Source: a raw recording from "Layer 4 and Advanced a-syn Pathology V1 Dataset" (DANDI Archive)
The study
Alpha-synuclein preformed fibrils, which seed Lewy-like aggregates, were injected into mouse primary visual cortex (V1), and neuronal calcium was imaged there in vivo months later. The files do not say whether this mouse received fibrils or was a control.

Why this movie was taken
It is one of many runs collected to follow V1 activity, here 13 months after injection in a live Thy1-jRGECO1a mouse. jRGECO1a is a red calcium indicator in excitatory neurons; it brightens when they fire and does not label aggregates. The run is labelled DG, read as drifting gratings; stimulus times are not stored. Two-photon imaging, one plane, 10 frames/s. Left: fluorescence, fixed contrast. Right: the same field as dF/F above each pixel's 30th percentile in this clip, black 0% to white +25%; fine speckle is noise, embossed edges are tissue motion. The clip is an excerpt (raw frames 858-1457 of 1500), 4 averaged per frame: 150 frames, 0-59.6 s. Frames were rigidly aligned (largest shift 4 px) and smoothed in time and space, so brief events are blurred; bleaching is uncorrected. Scale not recorded; orientation may be rotated or mirrored. Not chosen for content; it may be uneventful.

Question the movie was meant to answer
Does fluorescence change in cells or across the field during this run, and if so where, when and how synchronously, as distinct from noise, motion or drift?

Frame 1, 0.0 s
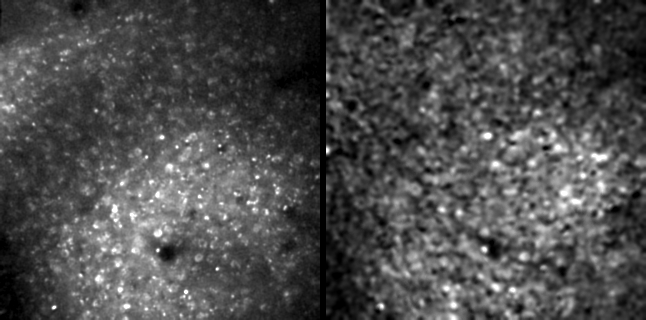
Excitatory neurons of the visual cortex fill this plane, embedded in neuropil, the mesh of dendrites and axons that gives the diffuse glow between cell bodies. When a neuron fires, calcium enters through voltage-gated channels and binds jRGECO1a, so brightness follows spiking closely; in other Thy1-jRGECO1a mice the signal halves within 0.1-0.2 s after a response (PMC6181368). Some somata appear as rings, as expected when the indicator is largely kept out of the nucleus. Many of the brightest spots are much narrower than these rings. They may be jRGECO1a accumulated in lysosomes, known in these mice (PMC6181368) and reported to be bright but unresponsive (PMC4846379). The dark round gap with one such spot at its rim is probably a blood vessel in cross-section, since blood carries no indicator. In V1, gratings normally drive sparse, orientation-tuned subsets of cells, while shared input or arousal can lift many together. The run probes whether such activity persists 13 months after injection; aggregates are not visible, and this animal's treatment is unknown.

The tissue already looks modestly and unevenly bright: scattered compact spots stand well above their own baselines, densest to one side of the vessel, over raised neuropil. A minority of cells may carry raised calcium, but most of these spots are too small to be whole somata. A single frame cannot establish firing or synchrony, and the paired dark and bright edges at the vessel suggest slight tissue displacement, which could mimic some of these signals.

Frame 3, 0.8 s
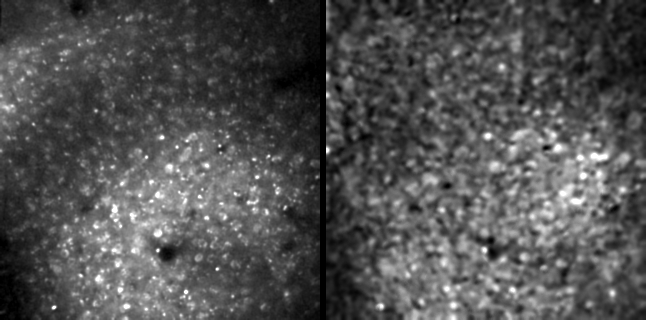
The same tissue keeps its raised signal, and no cell starts a clear new transient. The cluster of compact bright spots to one side of the vessel holds its pattern through all 0.8 s. That persistence argues against random speckle. It is also longer than a passing tail of earlier spiking should last, since jRGECO1a halves within 0.1-0.2 s in other Thy1 mice (PMC6181368). Continued firing could hold the signal up, but so could a small displacement or an indicator store that has yet to bleach.

Meanwhile the neuropil lifts slightly, by about 1%, through most of the field, including the side of the vessel away from that cluster, with no sharp front. Dendrites and axons pool the activity of many cells, so this may reflect weak shared input or a small change in arousal. A slight shift in focal depth could do the same: the vessel keeps its paired dark and bright edges, so the tissue still sits off its usual position. Uncorrected bleaching could also inflate the early baseline, though it would not produce a rise.

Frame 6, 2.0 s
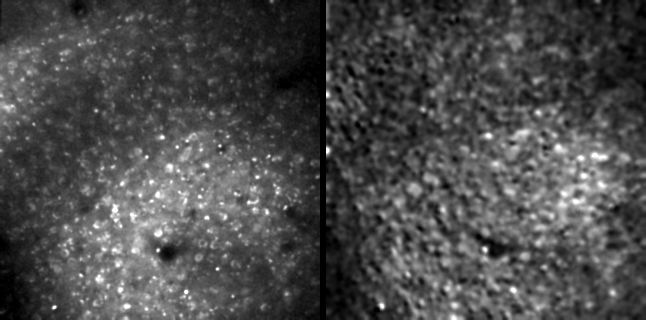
The diffuse neuropil rise seen at 0.8 s fades over about a second, while the group of compact bright spots to one side of the vessel stays raised. The fall is gradual and clearest in the tissue away from that group, which fits a brief shared input or arousal signal dying away. No cell shows a clear new transient. Two neighbouring spots in the cell-rich tissue stand out better by 2.0 s, but probably mostly because their surroundings dimmed.

Motion weakens this reading. From 1.6 s, slanted paired bright and dark edges spread through the tissue on the side away from the active group, and the dark margin around the vessel widens. The tissue there is probably shifting unevenly, beyond what rigid alignment can correct, so part of the earlier lift and its loss may be a change of focal plane. The persistent group shows less of this edging, but it too sits slightly displaced along one direction, so raised calcium there is possible rather than established; slow drift or bleaching is not excluded.

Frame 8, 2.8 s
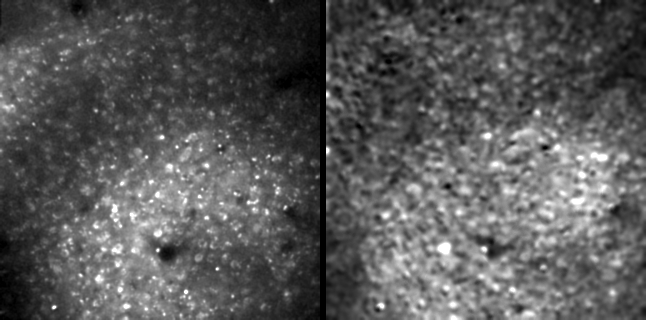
One excitatory neuron near the vessel, on the side away from the persistent group, now produces the first clear single-cell calcium transient of the clip. Its soma is indistinct at 2.0 s, moderately raised at 2.4 s, and by 2.8 s is about 34% above its baseline, a compact, filled spot beyond the display ceiling. It has no matching dark edge and its immediate surroundings reach only about 14%, so a burst of spikes loading jRGECO1a with calcium is more likely than movement. A much smaller spot in the cell-rich tissue beyond the vessel brightens with it, perhaps a second active cell or process. Temporal smoothing blurs the true onset, and without stimulus times a grating response cannot be told from spontaneous firing.

The neuropil rises with the neuron across the whole field, by about 3%, most in the tissue around and beyond the vessel and least in the band farthest from it. This could be shared input reaching many dendrites and axons at once; in mouse V1, neuropil signals are coherent over at least 200 micrometres (PMC5519560). The tissue is still displaced at this moment, so settling back within the plane cannot explain the lift, though a change in focal depth could. Strong firing is thus local, while a weak rise is shared by the field.

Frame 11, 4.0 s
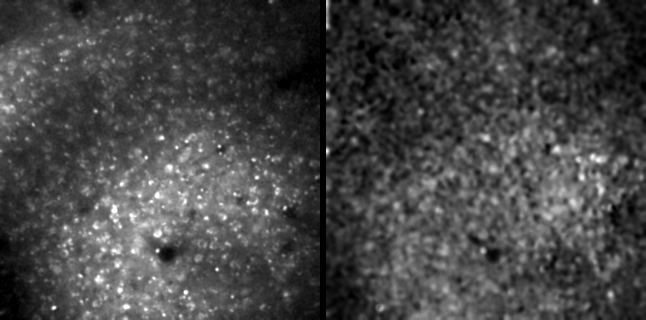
The excitatory neuron near the vessel finishes its transient: its soma stays at the display ceiling through 3.2 s, is only moderately raised at 3.6 s and merges with its surroundings by 4.0 s. A fall within about 0.8 s fits a short spike burst ending, with calcium pumped out of the cytoplasm and unbinding from jRGECO1a; saturation hides the true peak.

The surrounding neuropil dims over the same interval, most between 3.2 and 3.6 s, which could be shared input fading. However, the paired edging also clears then, and many small bright spots vanish with it, so tissue returning toward its usual plane probably explains part of the drop. That coincidence also makes my 2.8 s reading of the single-cell transient less secure: a brief focal shift could contribute.

In the persistent group, one elongated spot largely fades while several neighbours stay bright after the edging clears, favouring sustained calcium or slow drift over this motion episode.

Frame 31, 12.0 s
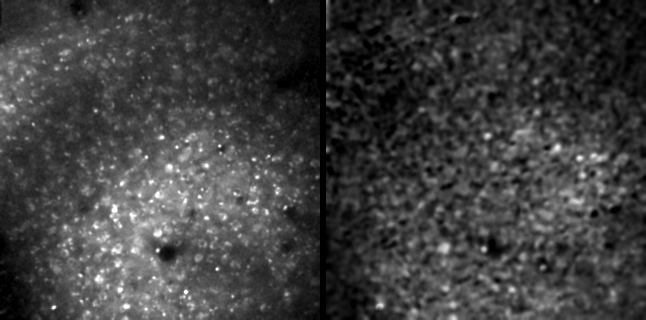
The neuron near the vessel fires its largest burst: from about 12% above baseline at 5.2 s its soma climbs steeply after 6.0 s to nearly 60% at 6.8 s, stays near that at 7.2 s, and falls to about 25% by 8.0 s. A smaller shoulder at 8.8 s is followed by a drop to about 13% at 10.0 s, close to its surroundings. A third, weaker rise has begun by 12.0 s. The burst fills the soma's whole width with no dark partner and needs no large displacement, so repeated spikes loading jRGECO1a with calcium are by far the likeliest cause, which makes the 2.8 s transient more credible. Repeated grating drive could cause this, but so could spontaneous bursting.

The burst is not entirely solitary. A small spot beside a ring-shaped soma at the field's edge jumps from about 12% to 33% between 6.0 and 6.8 s and is back by 7.6 s, and the neuropil lifts by about 2% across the field at the same time, which favours some shared input. The neuropil lifts again at 10.8 s without the neuron, so the two are not locked. The persistent group does not join with a comparable jump and stays modestly raised, while the neuropil ends dimmer than at 4.0 s, perhaps from weaker shared input, bleaching or a focal change. The small spot at the vessel's rim, paired with a dark edge, is more likely motion.

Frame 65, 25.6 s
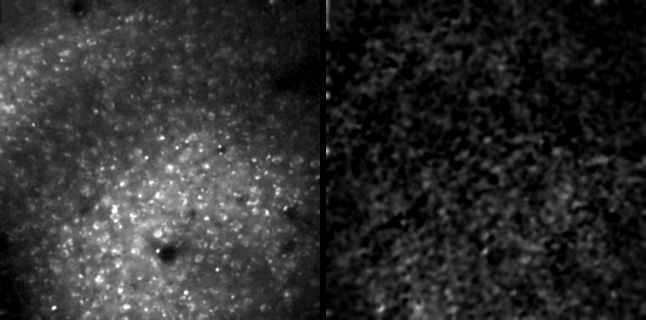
The neuron near the vessel fires twice more before falling quiet: its third transient peaks at 12.4 s at about 24% above baseline and fades by 13.6 s, and a fourth reaches about 18% at 15.2 s and is gone by 16.0 s. Each is smaller than the last and coincides with a lift of about 1% across the neuropil, which again hints at input shared by the field. From 16.8 to 18.4 s slanted edging sweeps the tissue, a displacement with no matching burst, and the neuron shows no clear transient afterwards.

Another signal then appears in the cell-rich tissue beyond the vessel, against a ring-shaped soma at the field's edge. A compact spot rises from about 2% at 22.0 s to about 19% at 22.8-23.2 s, dips by 24.0 s, but stays roughly 13-16% up to 25.6 s while its surroundings are near 6%. The rise comes while lateral displacement is small, and most neighbours do not match it, which favours one cell or process becoming active. Because jRGECO1a fades fast, the plateau would need continued firing; a slight change of focal plane at that spot is the main alternative.

The neuropil lifts briefly at 22.8 s but has dimmed broadly, and the compact spots of the persistent group have sunk from about 10% to 4% above their surroundings. Shared decline in spots and neuropil fits falling input, bleaching or slow focal drift, and the group's smooth fading makes sustained calcium less secure. The vessel-rim spot remains better explained by motion.

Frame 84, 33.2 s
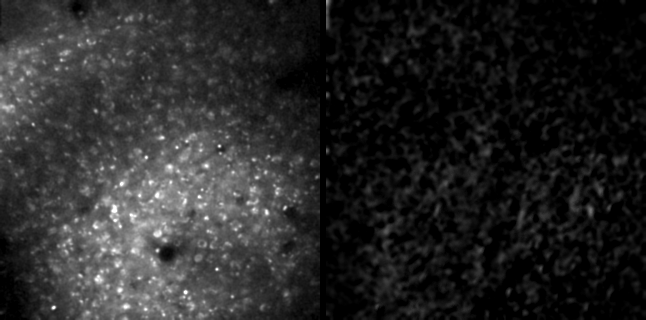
The neuron near the vessel stays quiet through 33.2 s, but the spot beside the ring-shaped soma at the field's edge does not: it holds about 10-16% above baseline, with surroundings near 2-6%, until 32.4 s, fades sharply at 32.8 s and is lost by 33.2 s. Ten seconds of raised signal could mean continued firing of one cell, because jRGECO1a would otherwise fade in well under a second. Its loss just as the tissue begins to shift also fits a process held in, then leaving, the focal plane. No other soma produces a compact, lasting rise. Quiet does not mean silent, since isolated spikes may raise jRGECO1a too little to survive the noise and smoothing.

The neuropil lifts by 1-2% at 26.4 s, and slightly at 30.4 and 32.4 s, without the neuron, yet ends dimmer than at 25.6 s. The persistent group's compact spots are faintly brighter at 25.6-29.6 s and then sink to the level of their surroundings; the timing follows sideways displacement, so motion probably accounts for much of it.

Displacement makes most of the remaining pattern. Slanted edging strengthens across the cell-rich tissue at 30.8 to 31.2 s, largely clears by 32.0 s, then returns as steeper streaks, so its direction probably changed. The vessel-rim spot disappears at 32.0 s, strengthening the motion explanation. Breathing or small body movements are possible causes.

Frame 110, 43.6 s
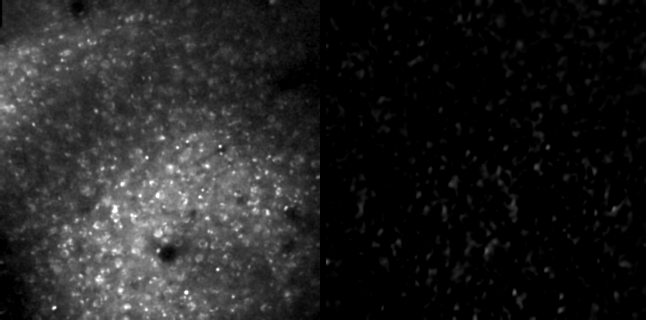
The excitatory neurons remain quiet through 43.6 s, with no soma producing a compact, strong transient like the earlier bursts. A faint soma-sized rise in the cell-rich tissue at 39.6 to 40.0 s is lost by 40.8 s and barely exceeds the background flicker, so I would not count it as firing.

The neuropil has fallen further since 33.2 s, mostly before 36 s, and now sits mostly at or below its baseline, where dF/F shows black and hides any further drop. The same somata, including ring-shaped ones, remain visible in the fluorescence, so the cells have not been lost and the plane has not moved far. A decline shared by cells and neuropil and continuing over tens of seconds probably reflects bleaching or slow focal drift more than falling arousal, though reduced shared input could contribute.

Displacement gives the strongest pattern of the interval: shallow slanted streaks cover the cell-rich tissue at 33.6 to 35.6 s, with a brief lift of the neuropil and of the vessel-rim spot around 34.8-35.2 s, and turn steeper by 37.2 s. Mild patchy edging returns from 41.6 s, and the weak rim spot re-emerges by 43.2 s, again consistent with displacement.

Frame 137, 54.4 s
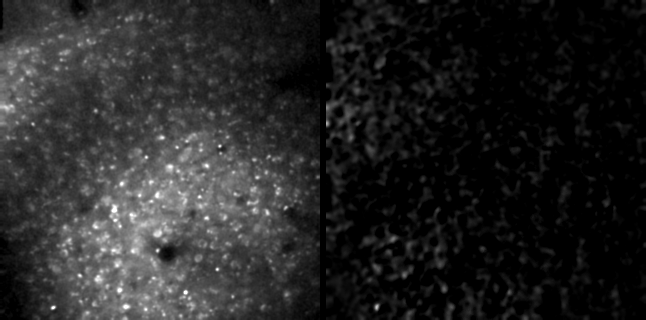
The neuropil sinks to its lowest level between about 45.6 and 49.2 s, then partly recovers in one step, and no soma fires a clear, compact transient. Between 49.2 and 50.0 s the whole field brightens by nearly 3%. The rise is nearly simultaneous but uneven: strongest on the side of the earlier persistent group, clear in the separate cell-rich band farthest from the vessel, weaker in the tissue beyond the vessel. The band then holds its level while the group's side fades by 51.6 s. A second lift peaks at 53.2 s on both sides of the vessel, lasts longest beyond it, and has mostly gone from the group's side by 54.0 s; the band is still raised at 54.4 s.

Bleaching cannot reverse, so it cannot alone explain my 43.6 s decline. A shared input to dendrites and axons, or arousal, could lift the field together like this. A slight tilt or focal shift seems more likely: the fine contrast of somata and bright spots drops near 48 s and stays low as the neuropil rises, slanted edging accompanies the 53.2 s lift, and by 54.4 s raised neuropil surrounds many soma-sized dark gaps, as if bright cells had defocused into their surroundings. Neuropil rising around inactive cells could look similar, and noise adds to the pattern.

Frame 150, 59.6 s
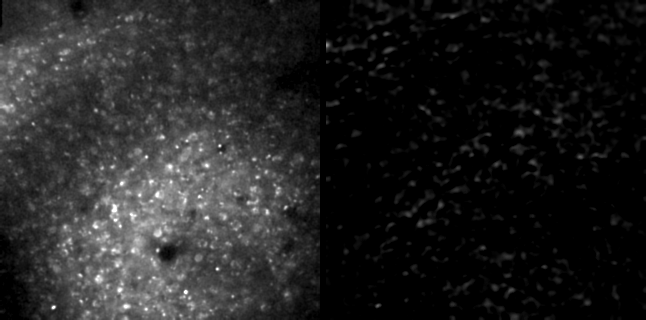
The excitatory neurons end the clip quiet: no soma produces a compact, lasting transient, and neither the neuron near the vessel nor the persistent group re-emerges. The neuropil falls by about 3% across the whole field between 54.0 and 55.2 s, including the band farthest from the vessel, which does not recover; a weak return at 56.0 s is mostly in the tissue beyond the vessel. Shared input ending could fall that fast, but so could a focal shift reversing, and soma contrast recovers over the same seconds, which favours focus.

Displacement probably explains most of what remains. Steep streaks around the vessel at 56.0 to 56.8 s give way to more oblique ones by 58.0 s, nearly clear at 58.8 s, then return at a shallow slant across several regions at 59.6 s. A change of direction shared by many cells suggests tissue movement rather than synchronous firing.

Across the clip, the best evidence for activity is therefore the repeated early transients of one neuron, which rose together with weak lifts of the surrounding field, and a briefer or weaker signal at one or two other spots. Broad changes on their own remain confounded by motion, focus and bleaching, and nothing here reveals an effect of fibrils.

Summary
Excitatory neurons in V1 admit calcium when they spike. jRGECO1a reports this in their somata, while the neuropil pools signals from many dendrites and axons. One neuron near the vessel gives the clear activity of this clip: it reached about 34% above baseline at 2.8 s, nearly 60% at 6.8 s, 24% at 12.4 s and 18% at 15.2 s, then stayed quiet. A spot beside a ring-shaped soma at the field's edge rose at 22.8-23.2 s and stayed raised until about 32.4 s. A group of compact spots to one side of the vessel began about 11% above its surroundings and sank smoothly to their level by about 32 s. Cells and neuropil dimmed together to a low at 45.6-49.2 s, rose across the field by nearly 3% at 50 s, lifted again at 53.2 s, and ended dim. That slow course probably reflects bleaching, focus and drift more than changing input; another run from this mouse falls by a similar amount.

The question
The movie answers it partly. Fluorescence does change in individual cells: the neuron's four transients far exceed those of its neighbours and do not follow displacement. They are not fully isolated. Small spots brightened with it at 2.8 and 6.8 s, and the whole field lifted by about 3%, 2%, 1% and 1% at about its four peaks, which favours sparse strong firing riding on weak input shared by the field. Other lifts, at 10.8, 22.8 and 26.4 s, came without that neuron. The lifts do not track sideways motion, but a focal change is not excluded, and similar lifts occur in a spontaneous run from another mouse, so they need not be visual. The recurring band in the kymograph follows lateral displacement and is mostly motion. The rise at 50 s comes with lost soma contrast, so a focal shift is its likelier cause. Without stimulus times, no grating response can be identified.

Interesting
First, the neuron near the vessel fired at intervals of about 4, 5.6 and 2.8 s, ever more weakly after the second burst. This could be tuned responses to gratings, adaptation or spontaneous bursting. I am confident of the transients, but not of any rhythm. Stimulus timing and the other raw frames would test it.

Second, the spot at the field's edge held its signal for about ten seconds, though jRGECO1a halves in 0.1-0.2 s in other Thy1 mice (PMC6181368). Continued firing could explain it, but a process may simply have moved into focus and out again. Confidence is low to moderate. Neuropil-subtracted traces with a structural reference channel would help.

Third, many of the brightest spots, including most of the persistent group, are only about a third as wide as the active soma. They dimmed by roughly 20-25% where their surroundings lost about 9-16%, and none burst. Lysosomal jRGECO1a, which is bright but responds poorly (PMC4846379), would look like this; faster bleaching, focal drift or slowly falling calcium could explain the dimming. A z-stack matched to each period and a lysosomal marker would separate these, and repeat sessions with post-mortem phospho-synuclein staining could test any link to pathology.

